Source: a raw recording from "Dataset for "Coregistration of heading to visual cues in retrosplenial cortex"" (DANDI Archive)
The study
The authors image calcium activity in mouse posterior dysgranular retrosplenial cortex, in local excitatory neurons or in incoming axons, to ask how this cortex relates the sense of heading to visual landmarks. Awake mice are head-fixed in a round, air-floated chamber with visual cues on its wall.

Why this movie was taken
It is one of many raw recordings and was not chosen for what it shows. It belongs to a set with two sets of wall cues, swapped between recordings; this one has the first set. Female mouse SKKS090 expresses GCaMP6s in excitatory neurons (Slc17a7-Cre); brightening reports calcium rises from firing. A motor turns wall and floor around the mouse in the first rotation block, lit according to the protocol. Heading starts at 92 degrees; full turns are completed at 17.6, 34.9 and 52.2 s. Cue positions are not recorded. One two-photon fluorescence panel, 1.63 µm per pixel (about 780 µm across), 150 frames 0.4 s apart, 0 to 59.6 s, an excerpt of a longer recording. Timing assumes 10 raw frames/s as in the paper; the file states about 20. Four raw frames are averaged per frame, so faster changes are blurred. Sideways motion was corrected by rigid shifts, but focus shifts remain; bleaching is uncorrected. The image is cropped, lightly smoothed, shown at fixed contrast and possibly rotated or mirrored.

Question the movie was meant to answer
Does the activity of individual neurons vary with heading relative to the chamber as it turns, and if so, how?

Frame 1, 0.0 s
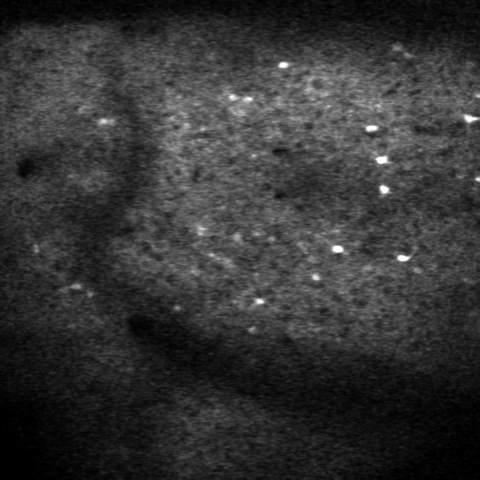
The excitatory neurons of this patch of retrosplenial cortex carry GCaMP6s, so a burst of spikes opens voltage-gated calcium channels and makes the soma brighten, then fade over a second or more. From other work, this area receives both visual input and head-direction signals from the anterior thalamus, and could tie the sense of heading to landmarks. Here the head stays fixed while the wall and floor turn, so the vestibular organs should report almost no rotation. Heading-related firing would have to come mainly from visual cues, with possible contributions from the moving floor, locomotion or arousal.

At the start, with heading at 92 degrees, a sparse set of roughly soma-sized cells is very bright, one with a short process attached, against a diffuse neuropil of dendrites and axons. Most neurons are hard to tell from that background, so they are probably at low calcium, and small dark spots are likely unlabelled or dim cell bodies and capillaries. The broad dark bands are probably shadows of surface vessels. One frame cannot separate firing cells from cells that are always bright through heavy expression or poor health. Cells tuned to heading should brighten at the same angle on each turn, about every 17.4 s.

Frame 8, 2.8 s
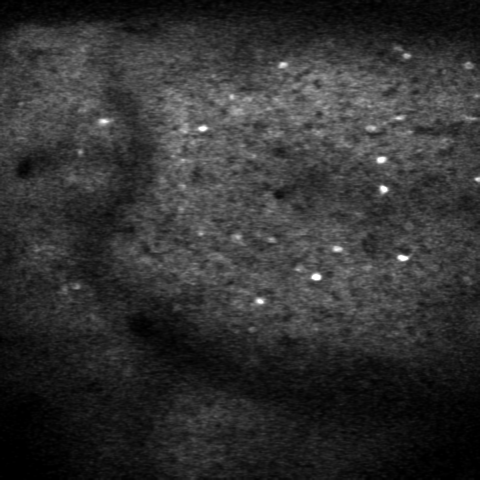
Different excitatory neurons are now taking over the activity. While the chamber turned about 55 to 60 degrees, some cells stopped or slowed their firing and others started. A close pair of cells, one near the right edge and two others bright at the start lose signal over a second or two, about as slowly as GCaMP6s lets go of calcium after spiking ends. By 1.6 s a faint upper soma and the moderately bright lower central one are brightening, and they keep climbing to 2.8 s, which suggests repeated spikes rather than one. The rises and falls occur in scattered cells while others stay steady, so a focus shift alone is unlikely.

The two neighbouring bright somata and the one with a process have stayed bright throughout, so they may be firing continuously or be bright for non-activity reasons.

This sequence is what cells preferring successive headings would produce, but spontaneous firing or arousal could also produce it. The test is whether the same cells repeat their order about 17.4 s later.

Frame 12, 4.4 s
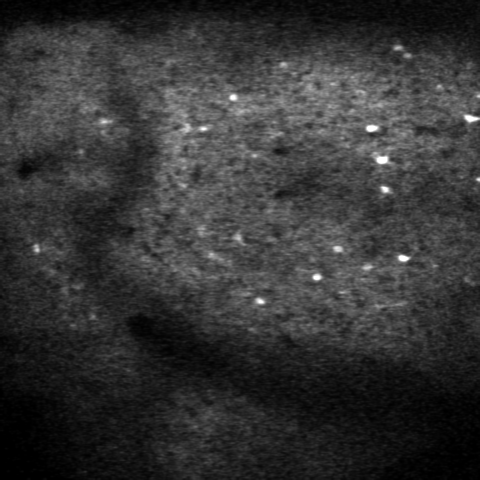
Several excitatory neurons that had just gone quiet fire again as the chamber turns another 33 degrees or so, while others fall silent. The elongated soma at the right edge, bright at 0 s and dim at 2.8 s, recovers from 3.2 s, and the one above the two neighbouring bright somata, which had also dimmed, follows from 3.6 s. One member of the close upper pair is back by 4.4 s, and a soma beyond the large vessel shadow climbs well above its starting level. Over the same seconds three somata that were bright at 2.8 s fade, probably as calcium is cleared and GCaMP6s releases it. Cells that pause and resume within two or three seconds are firing in bursts that need not follow heading. The staggered starts and opposite falls argue against one arousal surge or focus shift, though many cells do rise together at 4.4 s, so a slight focus change may add to it. GCaMP6s lag should place peak brightness roughly 10 degrees or more after the spikes.

One of the two neighbouring somata now dims slightly while the other stays bright, so it is probably active rather than permanently bright. A thin process visible only at 4.4 s could be an active dendrite or axon, or a small focus shift.

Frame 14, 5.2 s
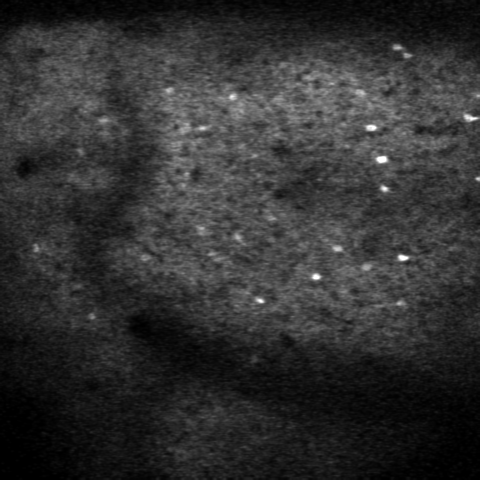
The handover between excitatory neurons continues at a smaller scale as the chamber turns another 16 degrees or so. An upper soma that was bright at 4.4 s loses much of its signal by 5.2 s, and a fainter one above it is already low at 4.8 s. Beyond the large vessel shadow, one soma fades stepwise and another more weakly. Slower firing and calcium clearance would do this, but about four in five of the bright cells dip together at 5.2 s, so a slight focus shift probably exaggerates these falls. Meanwhile a few faint somata appear, including one beside the shadow, though none nears the brightness of the strongest cells. Weak responses like these could be a few spikes or a slight focus shift.

The thin process seen at 4.4 s now leads to a small bright spot that appears at 4.8 s and remains at 5.2 s, while the process itself grows fainter. It could be a dendrite joining its soma, or a neurite crossing the focal plane.

The brightest neighbouring soma stays high, so sustained firing and non-activity brightness remain unresolved.

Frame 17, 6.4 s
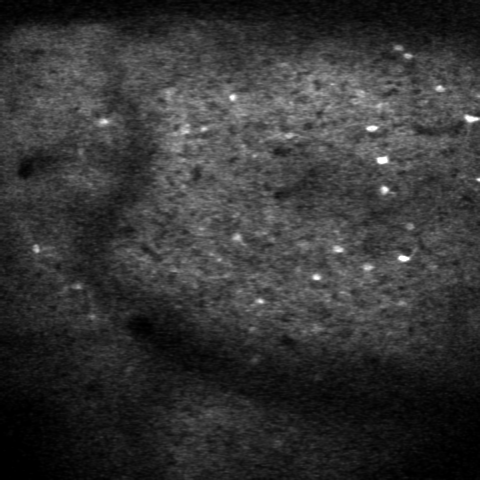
Firing passes to two more excitatory neurons as the chamber turns about another 25 degrees. A soma beside the upper part of the large vessel shadow, only faint at 5.2 s, brightens in each frame to 6.4 s, and another toward the upper right edge emerges at 5.6 s and also keeps climbing. Rises lasting a second or so suggest several spikes feeding calcium in faster than it is cleared. Meanwhile a lower central soma dims and an upper one near the shadow fades into the neuropil, as expected when firing slows. These opposite changes still fit different preferred headings, but no heading has yet been repeated.

The lowest of the three bright somata stacked toward the right becomes crescent-shaped at 5.6 s, dims, then recovers by 6.4 s, when short processes also show on several bright cells. Tissue probably moved slightly through focus, so that dip and the fainter newcomers at 6.4 s are weak evidence of spiking. The spot at the end of the thin process also fades, leaving its identity open.

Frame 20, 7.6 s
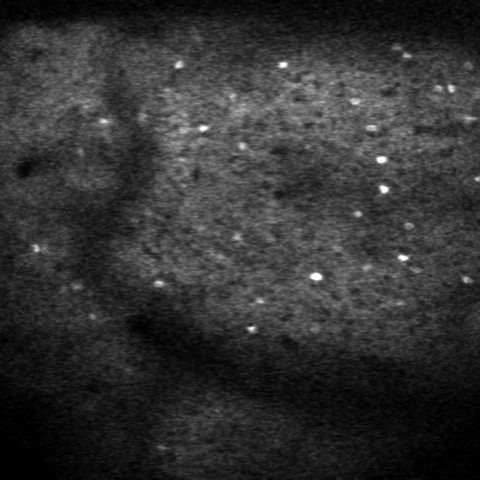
The chamber's next 25 degrees of turn recruit an unusually large group of excitatory neurons. The lower central soma that was already bright at 6.4 s climbs by 6.8 s, when one of two upper somata and a cell beside the soma toward the upper right edge also start to brighten. A ring-shaped soma about 50 µm from the process-bearing cell, silent until 6.0 s, flares to a peak at 6.8 s, near heading 230, and is already declining by 7.6 s, a short burst in a cell whose nucleus excludes the indicator. From 7.2 s others join across the field, including the second upper soma and one beside the lower vessel shadow. So many near-coincident starts could mean a visual cue entered view or arousal or locomotion changed. Against a uniform arousal surge, the neuropil does not brighten with them and other cells fall.

The top cell of the right-hand stack, which rose from 3.6 s, dims steadily, as do the bright soma at the right edge and one left of the process-bearing cell. Firing has probably slowed there while calcium is cleared. The short processes seen at 6.4 s vanish by 6.8 s, supporting a brief focus shift then, but the later rises persist and build, which favours spiking.

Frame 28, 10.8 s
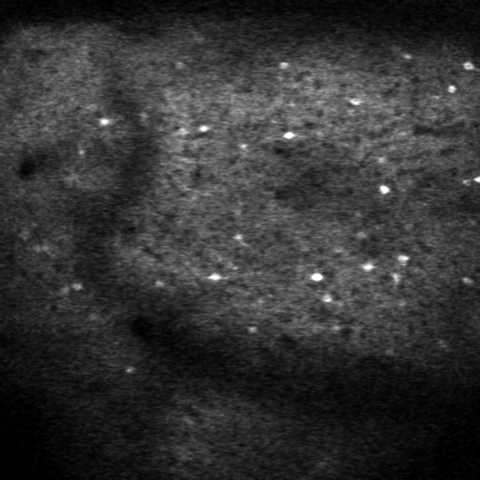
Activity keeps moving through the excitatory population as the chamber turns about 66 degrees more, and the large group from 7.6 s comes apart. One of the two upper somata loses over a third of its signal by about 9 s, while the other falls more slowly and is still visible at 10.8 s; the lower central soma stays bright throughout, so cells that started together do not share one duration. That weakens a single arousal pulse as the explanation for them.

New cells start in turn: one in the upper centre by 8.8 s, one left of the lower central soma from 9.6 s, and one to its right that builds from 9.2 s. Others join nearby and at the right edge around 10.4 to 10.8 s. A soma near the upper vessel shadow peaks around 9 s, then fades, and the ring-shaped soma that flared at 6.8 s is gone by about 9 s, both fitting short bursts.

In the neighbouring pair, the upper soma falls to about half its signal over some two seconds, showing that its earlier brightness probably reflected firing. Its partner below remains bright and unresolved. The first turn is still incomplete, so preferred headings remain a guess.

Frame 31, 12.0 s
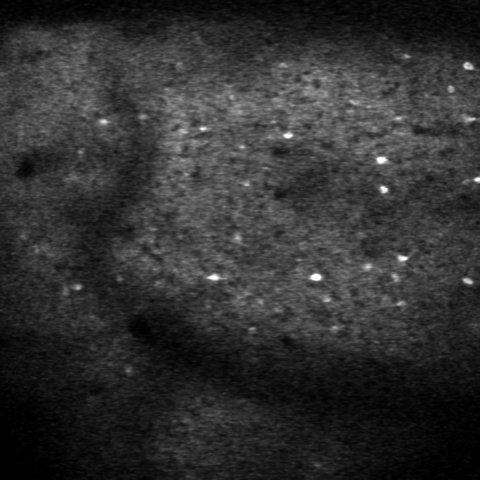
One excitatory neuron fires strongly as the chamber turns about 25 degrees more, while many recently active cells wind down. The soma just above the persistently bright one in the right-hand stack is weak through 11.2 s, jumps by 11.6 s and stays high at 12.0 s, a steep rise that suggests a burst. It is the upper member of the neighbouring pair, which sank before 10.8 s, so its firing has slowed and resumed within one turn; that fits irregular firing or more than one preferred angle better than a single narrow heading preference. A soma near the right edge, lower down, builds more gradually.

The cell to the right of the lower central soma fades over three frames, as do one below it and several in the upper field. Their gradual loss fits calcium clearance after spiking, though a slight focus shift may add to it. The lower central soma and the one to its left stay bright, suggesting continued firing.

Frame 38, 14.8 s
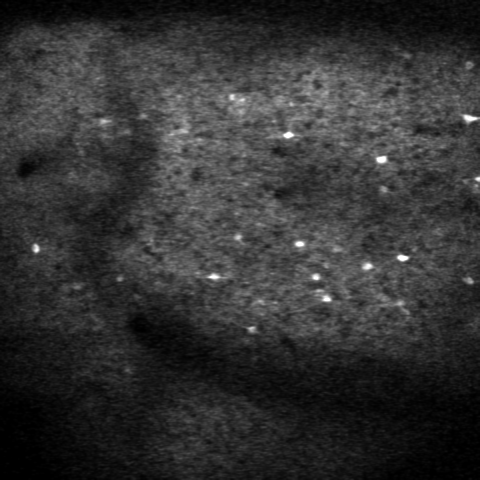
Activity shifts again as the chamber turns about 58 degrees. In the two closely stacked somata toward the right, the lower fades from 12.8 s and is at half its signal by 14.0 s, while the upper stays bright. This is the persistently bright cell left unresolved earlier, so its brightness probably reflected long firing rather than poor health, and the slow, six-frame fall fits calcium clearance better than a focus shift, though the upper cell is too bright on this display to reveal a small one.

The lower central soma also begins to dim. Within about 60 µm, one neighbour below brightens from 12.4 s and another above rises from a trace at 12.8 s to bright by 14.8 s. Adjacent excitatory neurons therefore change in opposite directions, as if each had its own drive. Beyond the vessel shadow, a soma dim at 12.8 s is bright at 13.6 s and stays so, probably after a burst, and one near the right edge strengthens from 14.0 s.

Successive heading preferences remain possible, but the first turn ends only at 17.6 s.

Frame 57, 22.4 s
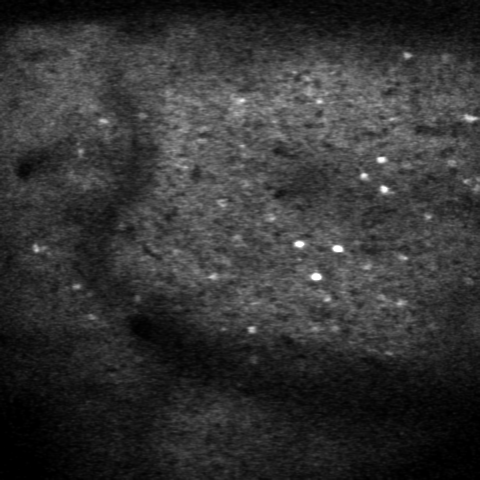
Excitatory neurons keep trading activity as the chamber crosses one full turn at 17.6 s and begins repeating headings. The upper central soma winds down after 16.0 s and is absent by about 19 s. A soma right of the lower central group, still faint at 16.8 s, is very bright by 18.0 s and remains so at 22.4 s, probably from sustained spiking. It is the cell left of the process-bearing one that was bright at 0 s, so it has now been active at heading 92 twice, one turn apart, the first candidate for a heading-linked response. Another, between the two stacked somata, joins by 20.0 s and persists. If these onsets reflect heading, they should recur near 35 and 37 s.

The lower stacked soma brightens at 16.0 s, weakens, then recovers by 20.8 s. This is the persistently bright cell of the first turn, and its weaker signal at 18.4 to 20.0 s argues against simple heading tuning, although focus shifts may contribute.

The upper stacked soma stays bright across roughly 157 degrees, unlike a narrowly tuned cell.

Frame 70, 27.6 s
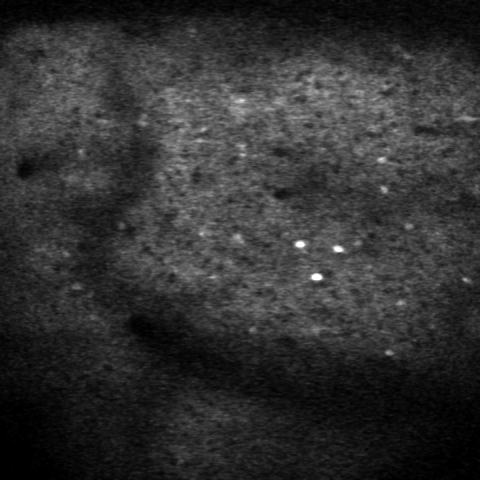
Many excitatory neurons wind down as the chamber turns about 108 degrees, but one repeats its earlier response at the same heading. The ring-shaped soma that flared at 6.8 s is silent from about 12 to 22.4 s, lights again from 22.8 s, peaks at 24.4 s and is low by 26.0 s, with a weaker second bump after that. Its two peaks fall near headings 232 and 236 degrees, one turn apart, so it is the best candidate so far for heading-linked firing.

Elsewhere, the middle soma of the right-hand stack weakens from 24.0 s and is lost by 27.6 s. The lower one holds until about 24.8 s, then fades; the upper flickers, so small focus shifts probably contribute. Cells beyond the vessel shadow and the elongated one at the right edge also fade. A lower soma appears at about 23 s and persists.

The headings that accompanied the broad recruitment at 7.6 s recur around 25 s, yet no comparable group starts. This weakens a heading-locked visual cue as the cause of that recruitment and favours a change in arousal, locomotion or spontaneous activity for most of its cells.

The lower central trio stays bright throughout. For the right-hand member, that makes roughly 190 degrees since 18.4 s, unlike narrow heading tuning.

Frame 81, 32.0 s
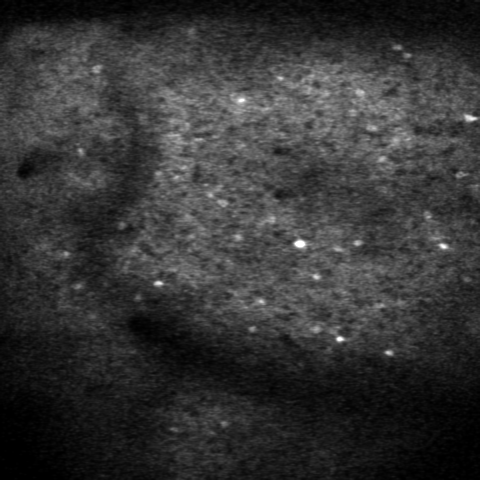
Firing in the lower central trio winds down as the chamber turns about 91 degrees, and scattered neurons elsewhere become active. The right-hand member weakens from 28.4 s and is barely visible by 32.0 s, ending more than 200 degrees of sustained brightness. The lowest stays high until about 31 s, then dims quickly, while the left-hand one remains bright. Such unequal decay points to calcium clearance after firing slows in each cell separately, rather than a shared loss of focus.

The lowest member also dimmed at nearby headings late in the first turn, near 15 s. This is a hint of a repeat, but the first dip was brief, and prolonged firing and two turns cannot establish tuning.

Another ring-shaped soma, in the central field, stands out at 28.4 s, as expected when GCaMP6s is largely excluded from the nucleus, then quickly fades. Cells at the upper right edge and one beyond the vessel shadow brighten by 30.4 s, the latter only transiently. Another below the trio is strong by 32.0 s, when many faint somata also appear, partly perhaps through a focus shift.

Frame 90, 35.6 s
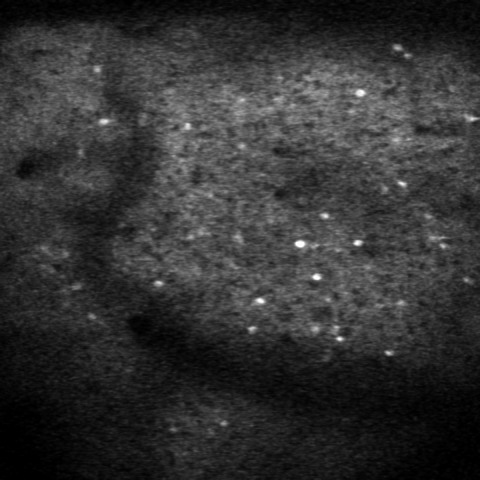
Excitatory neurons around the lower central group become active as the chamber turns about 75 degrees and completes its second turn at 34.9 s, but the one expected to return does not. The trio's right-hand member, active at heading 92 at 0 s and again from about 17 s, stays weak through 35.6 s, which weakens the case that heading drives it. The cell that brightens beside it is a different neuron about 34 µm farther right: it builds from 31.6 s, sags, and steps up sharply at 35.6 s.

The trio's lowest member, faintest near 33.2 s, rises from 34.0 s and is bright by 34.8 s, so its fade was a pause. A neuron above the trio follows, while the left-hand member stays bright throughout.

Elsewhere, two cells toward the right are bright by 34.4 s, and one beyond the vessel shadow joins by about 35 s. The upper central cell and one near the right edge fade, probably clearing calcium after firing slows. Many cells brighten together at 34.0 s, so a brief focus change may add to the rises, but the staggered, opposing changes argue against one shared arousal surge.

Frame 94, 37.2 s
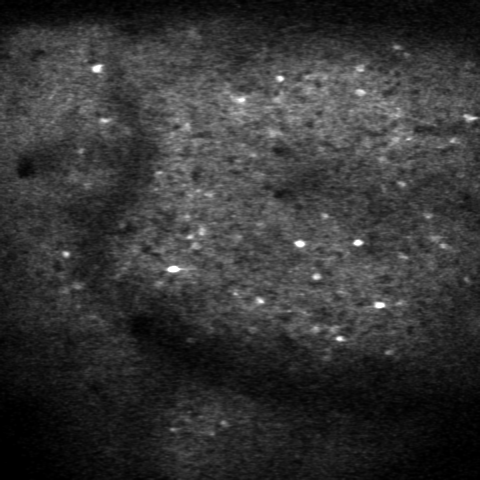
A fresh set of excitatory neurons fires as the chamber turns about 33 degrees into its third turn. A soma near the lower vessel shadow, not visible at 35.6 s, is bright at 36.0 s and intense by 36.8 s; another, below and right of the trio, climbs from 36.0 to 37.2 s. Beyond the shadow an upper soma builds steadily, and two upper central cells follow at 36.0 and 36.8 s. Second-long climbs suggest repeated spikes outpacing calcium clearance. The short process beside the brightest newcomer may be an active dendrite.

The trio's lowest member and the neuron above it fade somewhat again, so their resumption was brief, while the left-hand member and the newcomer beyond the right-hand member hold. The true right-hand member stays weak, so its onset near 17 s has not recurred one turn later. The soma between the two stacked cells, which fired from about 20 s, is also silent at the matching heading near 37 s. The two somata that climbed at similar headings in the first turn (1.6 to 2.8 s) lie elsewhere than these newcomers. Most of this activity therefore does not repeat with heading.

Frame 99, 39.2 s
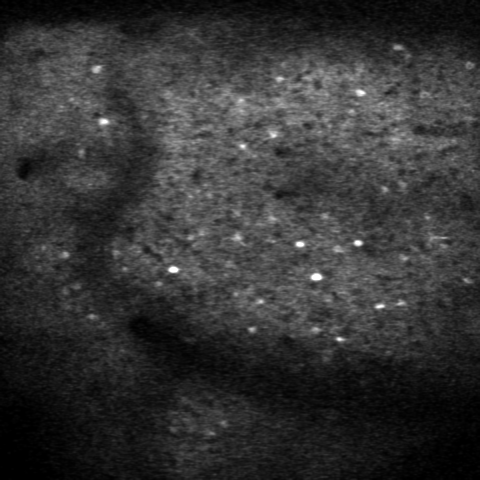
The trio's lowest neuron fires again as the chamber turns about 42 degrees, to roughly a quarter of the way through its third turn. Its soma builds from 37.6 s, is intense by 38.4 s and stays so, probably because repeated spikes outpace calcium clearance. Having also risen from 34.0 s and then faded, it has two onsets less than 90 degrees apart, which fits irregular bursts better than one narrow heading preference. The left-hand member remains bright, as does the neuron about 34 µm beyond the right-hand member, which has now fired for about four seconds.

Elsewhere activity passes between cells. The two upper central somata and the upper one beyond the vessel shadow fade, while the soma below the latter strengthens. An upper central neuron appears at 38.0 s and soon weakens, and its neighbour emerges at 38.8 s. The intense cell near the lower vessel shadow persists, but its process is lost, through falling dendritic calcium or a small focus shift.

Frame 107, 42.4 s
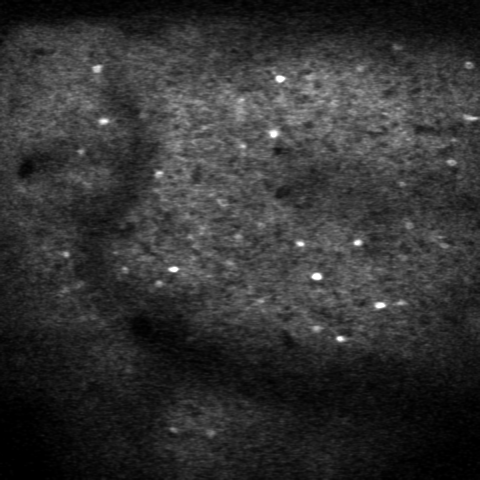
A few more excitatory neurons start or strengthen as the chamber turns about 66 degrees, and the ring-shaped soma responds at its own heading for a third time. It is dark from 34.8 to 40.4 s, lights from 40.8 s, is brightest at 42.0 s and declines by 42.4 s. The peak is weaker than before but falls near heading 242, against about 232 and 236 on the earlier turns, which makes chance less likely and heading-linked firing the best explanation for this cell.

Two somata in the upper centre, dimmer at 39.2 to 39.6 s, strengthen from 40.4 s and are intense by 42.4 s, a build-up that suggests repeated spikes. Near the right edge an elongated cell emerges at 40.4 s and strengthens, and a soma below it brightens by 40.8 s and holds. Meanwhile the upper right soma fades stepwise and is nearly lost by 42.0 s, probably clearing calcium as its firing slows.

The upper central pair is not the pair that joined the broad recruitment at these headings in the first turn, and no comparable group starts.

The trio's left-hand and lowest members stay bright, as does the neuron beyond the right-hand one, whose activity has spanned about 140 degrees since 35.6 s, which would mean broad tuning at best, or sustained firing unrelated to heading.

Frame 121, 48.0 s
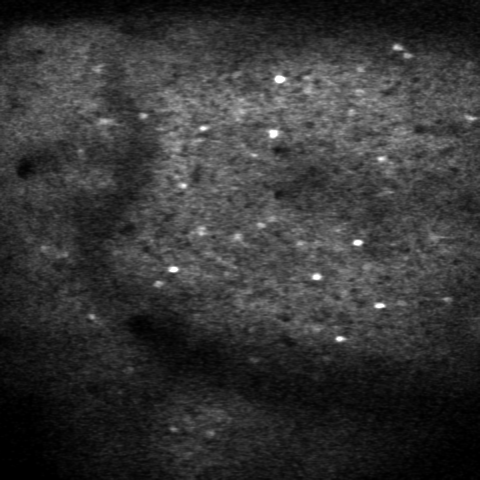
One long-active excitatory neuron quiets and other cells start as the chamber turns about 116 degrees. The trio's left-hand member dims from 43.2 s and is weak through 48.0 s, probably as calcium is cleared after firing slows. Several cells, including the neuron beyond the trio's right-hand member, also dim around 44.0 to 45.6 s, but recover by 46.0 to 47.2 s. That shared dip may be a slight focus shift; the left-hand cell's lasting loss is better evidence of reduced firing. The ring-shaped soma fades after 42.4 s and is dark by 46.4 s, so its third response was again short.

Beyond the vessel shadow, the top soma and then the one below it fade. A soma right of the shadow appears by 46.0 to 47.2 s; the upper member of the neighbouring stacked pair, long silent, returns over the same seconds; and another, in the upper field, is bright at 48.0 s.

The neuron beyond the right-hand member has now been active for about 257 degrees, and the lowest stays bright at headings where it had weakened on the second turn, while the left-hand cell, bright then, is weak. These cells' activity does not repeat with heading.

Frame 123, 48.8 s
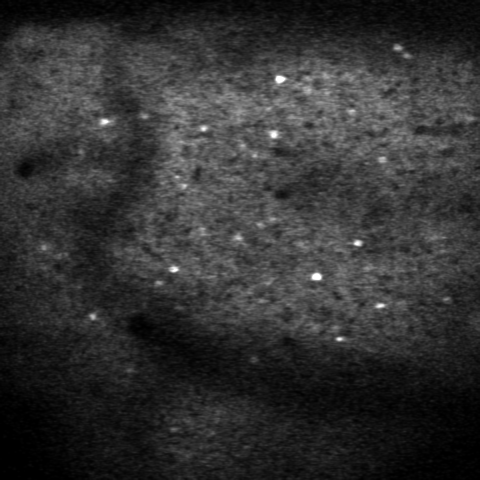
Two excitatory neurons beyond the vessel shadow brighten as the chamber turns about 17 degrees. The upper one, which had dipped by 48.0 s, is clearly brighter by 48.4 s and strong at 48.8 s, probably from a renewed run of spikes; another, much lower, rises by 48.4 s. Cells beyond the shadow also rose near 13.6 s and 30.4 s, at headings within roughly 15 degrees, but the strong riser at 13.6 s was a different neuron, and the upper one here was silent at 30.4 s. They do not amount to one cell repeating its response.

The lower of the two upper central somata dims slightly, as do several cells toward the right, and the elongated cell at the right edge is lost by 48.8 s. Calcium clearance may contribute, but two thirds of the bright cells fall together, with small dark profiles changing shape, which suggests a slight focus shift. The trio's lowest neuron holds against this trend, so not every change is shared.

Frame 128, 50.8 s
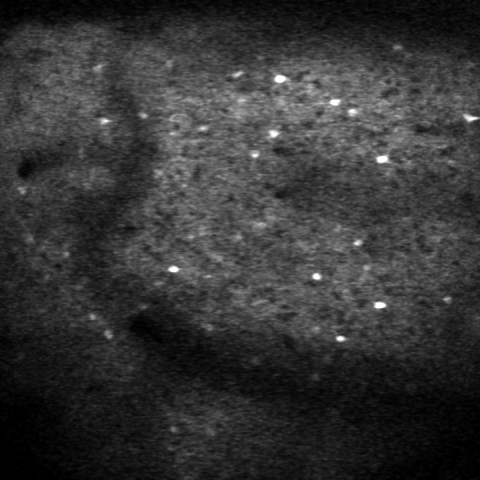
A new set of excitatory neurons starts firing, mostly toward the right, as the chamber turns about 42 degrees and nears the end of its third turn. The upper member of the neighbouring stacked pair, weak at 48.8 s, is bright by 49.6 s and intense from 50.0 s. An upper neuron is just visible at 49.6 s and climbs to 50.8 s, when its neighbour brightens too. A smaller soma below the upper central pair joins at 50.0 s and holds. These staggered, sustained rises fit separate runs of spikes better than one focus shift or arousal surge.

The elongated cell at the right edge returns from 49.6 s. It also emerged at 40.4 s, roughly 190 degrees earlier, unlike a single narrow preference, though its brief loss could have been a focus shift.

Beyond the vessel shadow, the upper neuron that brightened at 48.8 s stays active, sagging only slightly at 50.8 s, so its firing is sustained rather than a short response to one heading. Several faint somata and a ring-shaped one appear only at 50.8 s and may reflect a focus change.

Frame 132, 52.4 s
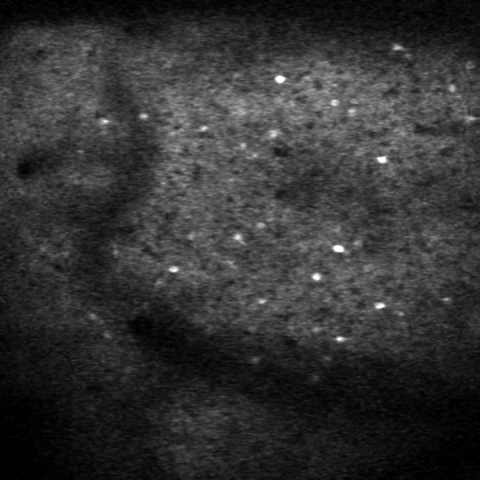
Neighbouring excitatory neurons swap activity as the chamber turns about 33 degrees and completes its third turn. In the lower field, right of centre, the original right-hand member of the trio, invisible at 50.8 s, appears at 51.2 s and is intense by 52.0 s, probably through repeated spikes. The bright neuron about 34 µm away fades over the same second. Such opposite changes suggest separate drive to each cell, though a focus shift could contribute. Nearer the centre, another soma brightens by 51.6 s with a short process, probably a dendrite.

The smaller soma below the upper central pair shrinks to a trace, and the two upper neurons that rose together dim by 52.4 s. Their activity was brief, as expected when spiking slows and calcium clears. The elongated right-edge cell fades too, but the loss of the ring-shaped soma that appeared at 50.8 s suggests some focus change.

The right-hand member's onset, near heading 72, lies about 10 to 20 degrees before its onset at the end of the first turn, and it was already bright at heading 92 at 0 s. It was weak at the end of the second turn, however, so it has been active at this heading on three of four passes, which suggests but does not show a heading link.

